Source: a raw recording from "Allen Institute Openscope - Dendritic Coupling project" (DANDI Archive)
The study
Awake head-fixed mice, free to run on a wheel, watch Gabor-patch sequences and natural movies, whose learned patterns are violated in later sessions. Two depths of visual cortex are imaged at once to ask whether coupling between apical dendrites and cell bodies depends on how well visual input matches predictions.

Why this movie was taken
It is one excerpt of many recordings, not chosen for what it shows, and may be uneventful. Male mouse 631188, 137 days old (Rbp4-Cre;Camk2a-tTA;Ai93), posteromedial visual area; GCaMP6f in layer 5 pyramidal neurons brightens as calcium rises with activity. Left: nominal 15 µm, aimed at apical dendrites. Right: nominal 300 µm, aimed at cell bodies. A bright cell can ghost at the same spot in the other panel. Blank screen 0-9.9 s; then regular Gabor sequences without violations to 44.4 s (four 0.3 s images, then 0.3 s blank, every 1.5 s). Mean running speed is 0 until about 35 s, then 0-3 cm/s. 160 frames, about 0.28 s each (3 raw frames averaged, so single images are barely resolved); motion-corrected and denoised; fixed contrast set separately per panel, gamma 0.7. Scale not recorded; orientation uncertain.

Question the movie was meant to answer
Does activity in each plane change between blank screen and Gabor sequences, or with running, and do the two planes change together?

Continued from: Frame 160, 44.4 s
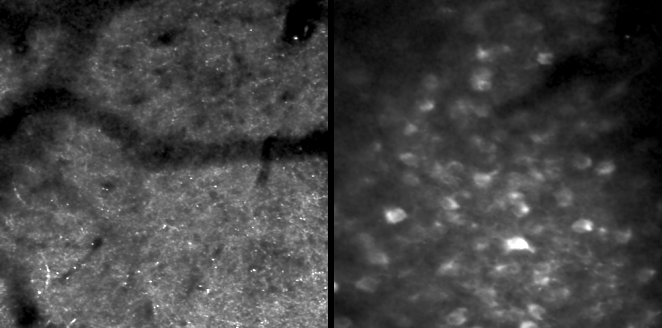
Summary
Layer 5 pyramidal neurons combine input to their deep cell bodies with feedback onto layer 1 tufts, linked by back-propagating and dendritic calcium spikes. GCaMP6f shows the resulting calcium, rising quickly and clearing over about a second. In this movie, activity passed between small, changing sets of neurons. With the screen blank, single somata burst at staggered times and scattered dendrites lit up, most widely at 2.5-2.8 s. Gabor onset near 9.9 s brought no broad rise, though a compact dendritic cluster flashed in four of the first five sequences. Three somata brightened together at 21.8 s while a branched dendrite was already active. Scattered dendrites lit up at 29.0 and 31.0 s. From about 34-35 s, as slow running began, somatic bursts became more frequent. About six somata and a branched dendrite brightened by 36.9 s, and a wider dendritic event at 38.3 s accompanied renewed firing of three of them. At 44.4 s a dendrite pair last lit at 5.3 s flashed again.

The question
This movie answers partly. Neither plane showed a clear, sustained rise from blank screen to Gabor sequences at rest, and no cell followed the sequence reliably. One ring-shaped soma flared five times (18.7, 21.8, 32.4, 33.8, 36.9 s), always near a sequence boundary, but skipped most of them. Somatic bursts were about three times as frequent after 35 s as before. That increase began slightly before the reported running; another mouse's slow run in the same task brought no such rise, and this mouse's deep plane fluctuated comparably in a session without running. Running's effect is therefore unresolved. The planes do change together in places. A row of layer 1 puncta brightened with one soma about four soma widths away at 12.3, 31.6, 34.9 and 41.1 s, and faintly at 43.3-43.6 s, at rest and during the running period. A punctum matched a corner soma at 14.2, 18.7 and 34.4 s. Time-shifted data rarely gave such repeats. Diffuse signal also rose and fell together in the two planes, which shared neuropil activity or a technical cause could explain. Other dendritic events had no visible soma (31.0, 44.4 s). In V1, tuft events almost always accompany somatic ones, and neither running nor visual stimulation changes this coupling (PMC6974354), so unseen parents are likely.

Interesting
First, the row of puncta and its soma could be body and tuft of one neuron, coupled in every burst seen. Confidence is moderate that they fire together and low that they are one cell, because shared input would look the same. Tracing the dendrite between planes, or filling the cell, would test it.

Second, the ring cell was flat through 34.4 s, climbed from about 35.5 s, jumped near 36.9 s and remained bright at 39.9 and 44.4 s. Its firing could be raised by running or arousal. Confidence is low, from one running period; many running bouts on a blank screen, with pupil tracking, would test it.

Third, dendritic events varied in duration: the branched edge dendrite held a steady level from about 20.9 to 21.8 s, whereas most others faded within two or three frames. The long one could be a plateau potential or repeated spikes. The difference is clear, its cause uncertain; faster imaging, voltage imaging and local NMDA-receptor block could separate these.

Somata were also co-active in small groups, but at rest pairs firing together more than once were no commoner than in time-shifted data, so chance overlap is enough to explain them.

